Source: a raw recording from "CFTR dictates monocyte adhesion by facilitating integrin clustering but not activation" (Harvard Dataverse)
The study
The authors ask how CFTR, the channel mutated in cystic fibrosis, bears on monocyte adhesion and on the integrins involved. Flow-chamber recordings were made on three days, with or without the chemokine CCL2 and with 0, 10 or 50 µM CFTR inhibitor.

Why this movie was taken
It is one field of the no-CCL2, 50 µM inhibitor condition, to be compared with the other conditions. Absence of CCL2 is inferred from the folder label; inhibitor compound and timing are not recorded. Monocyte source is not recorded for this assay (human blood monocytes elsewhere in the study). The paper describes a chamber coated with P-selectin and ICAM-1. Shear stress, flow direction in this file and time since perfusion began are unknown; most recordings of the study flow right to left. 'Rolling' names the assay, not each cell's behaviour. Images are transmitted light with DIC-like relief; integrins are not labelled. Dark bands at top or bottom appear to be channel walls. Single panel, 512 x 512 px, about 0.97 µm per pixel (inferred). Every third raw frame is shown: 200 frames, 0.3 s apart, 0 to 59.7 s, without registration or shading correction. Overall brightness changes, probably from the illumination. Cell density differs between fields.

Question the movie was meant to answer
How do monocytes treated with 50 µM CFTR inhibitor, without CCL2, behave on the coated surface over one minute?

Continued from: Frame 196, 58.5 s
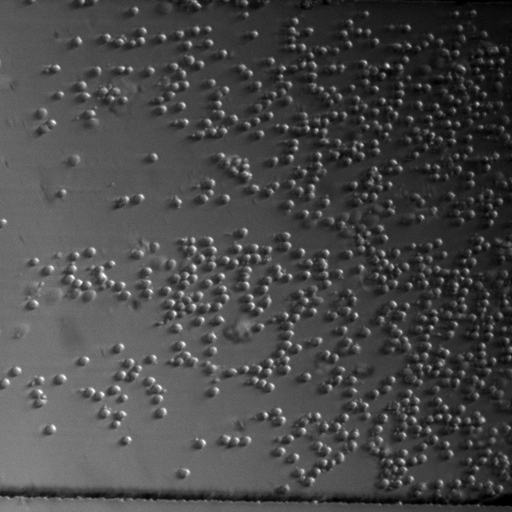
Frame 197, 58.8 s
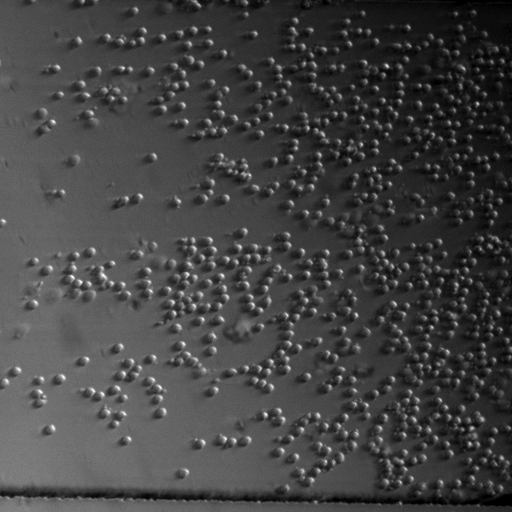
Packed monocyte groups are loosening again because neighbours release the wall unequally. In the upper midfield, the group that had packed against slower monocytes now stretches along the flow. Some members slip about 10 µm and pass a resident that scarcely moves, while the rear cells hold. Contact with better-held cells therefore delayed these monocytes only briefly, as expected if their own P-selectin–PSGL-1 bonds are few and short-lived.

The lower-midfield string loses its end in the same way: its leading cell blurs and slides about 8–9 µm away from the next cell, probably lifting or tumbling on few bonds. Near the lower wall, the tight heap begins to open. In the row of three, the leader advances about 5 µm and the middle cell about 4 µm, while the last barely moves.

Upstream, a cluster newly appears in the crowded midfield, probably from faster flow. Most other cells hardly shift, and the flattened holders keep their places.

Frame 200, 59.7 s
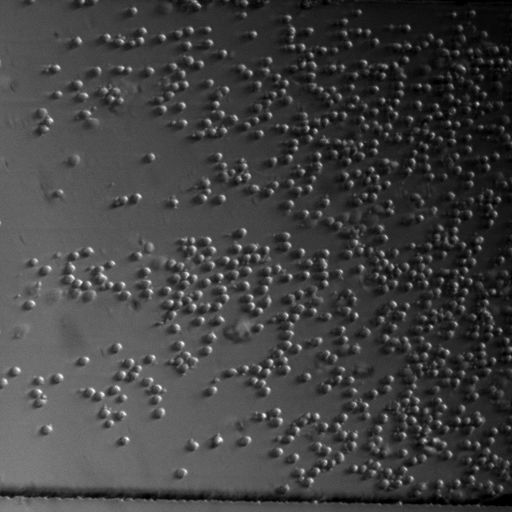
Shared wall contacts fail and reform right to the end of the minute. In the lower crowded region, a second tight heap slips roughly 35 µm, mostly between 59.1 and 59.4 s, then brakes, as though several members regained P-selectin–PSGL-1 bonds together. Nearer the lower wall, the earlier heap stretches along the flow, its leaders about 30 µm ahead. The cluster newly arrived in crowded midfield has not settled: it slides on by some 40 µm.

The cell leaving the lower-midfield string is caught again by 59.1 s, packing against held monocytes just downstream. In the row of three, the middle cell appears to run onto the leader in the last 0.3 s while the last one holds, so separate wall contacts do not ensure a secure grip.

Most sparse singles creep or hold. Overall, inhibitor-treated monocytes without CCL2 are captured and roll intermittently; some hold, and at least three holders have flattened in place. Selectin bonds can explain the rolling. The flattening points to integrin-supported arrest in a minority, though no integrin is labelled, and any CFTR effect remains untested here.

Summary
Perfused monocytes meet a wall said to carry P-selectin and ICAM-1. PSGL-1–P-selectin bonds probably catch them and let them roll as bonds form ahead and break behind; β2 integrins on ICAM-1 could strengthen the grip. The wall is already heavily populated at 0.0 s. Most moving singles creep at about 1–5 µm/s, a few near 12 µm/s, with stop-and-go slips, while many others hold.

Aggregates slide at about 10–60 µm/s with faster dashes, brake beside slower residents and open up, as at 16.8–18.9, 33.6–36.0 and 59.1–59.7 s. Further aggregates arrive from faster flow (25, 28 and 43 s), one crossing roughly 190 µm in 0.3 s before braking. Release is as abrupt: settled cells or whole aggregates leave at 9.6, 20.4 and 47.7 s. Capture still outpaces loss: countable cells rise about 1.5-fold over the minute, and nearly twofold in the downstream half.

At least eight isolated monocytes in the sparser half stay within about 3 µm throughout. Three holders flatten in place, one from about 12–18 s, one from about 27 s and one more slowly.

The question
Without CCL2, monocytes treated with 50 µM inhibitor show abundant capture, slow intermittent rolling, frequent release and recapture, and net accumulation. A minority hold for the minute, and at least three of these probably spread; most cells remain round. The movie answers the descriptive question clearly for capture and rolling (4.8–10.8 s; 0.0 versus 59.7 s), and partly for arrest. Stable positions at 0.0, 18.9, 37.2, 54.6 and 59.7 s support firm holding without identifying the bond, and crowding prevents following most cells. It cannot say what CFTR inhibition changed: that needs the 0 and 10 µM and CCL2 fields, matched for shear, density and perfusion time.

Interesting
1. Some held monocytes flatten without added chemokine. One, sharp at 0.0 s, loses about a fifth of its relief by 18.9 s and about half by 57 s; a second loses over 40% and a third about 30%. A held neighbour and marks on the wall stay sharp, so defocus is unlikely. The persistent faint bodies, which moving cells cross without displacing, may be earlier examples. Confidence is fairly high for flattening, low for its cause. In neutrophils, P-selectin with ICAM-1 can activate β2 integrins within about a minute without chemokine (PMC9692129). A clustering defect is reported in cystic fibrosis monocytes (PMC13685610), so flattening deserves comparison across inhibitor doses. Interference reflection would confirm it, and β2 blockade would test integrin dependence.

2. Aggregates slip faster than singles, then brake as they open. Their drag may fall on few wall bonds until more members settle. The pattern is secure, the mechanism only likely. Compare dissociated suspensions, and image wall contacts by TIRF. Platelet labelling and PSGL-1/L-selectin blockade would identify the cell–cell links.

3. Neighbouring singles differ persistently: some hold while others roll past. At 44.4–48.0 s a flattening cell keeps its place while two round partners slip away. Monocyte subsets, receptor number, time on the wall or patchy coating could explain this. The difference is clear, its cause unknown. Label CD14/CD16, PSGL-1 and active β2 integrin, map the coating, and track individual cells.

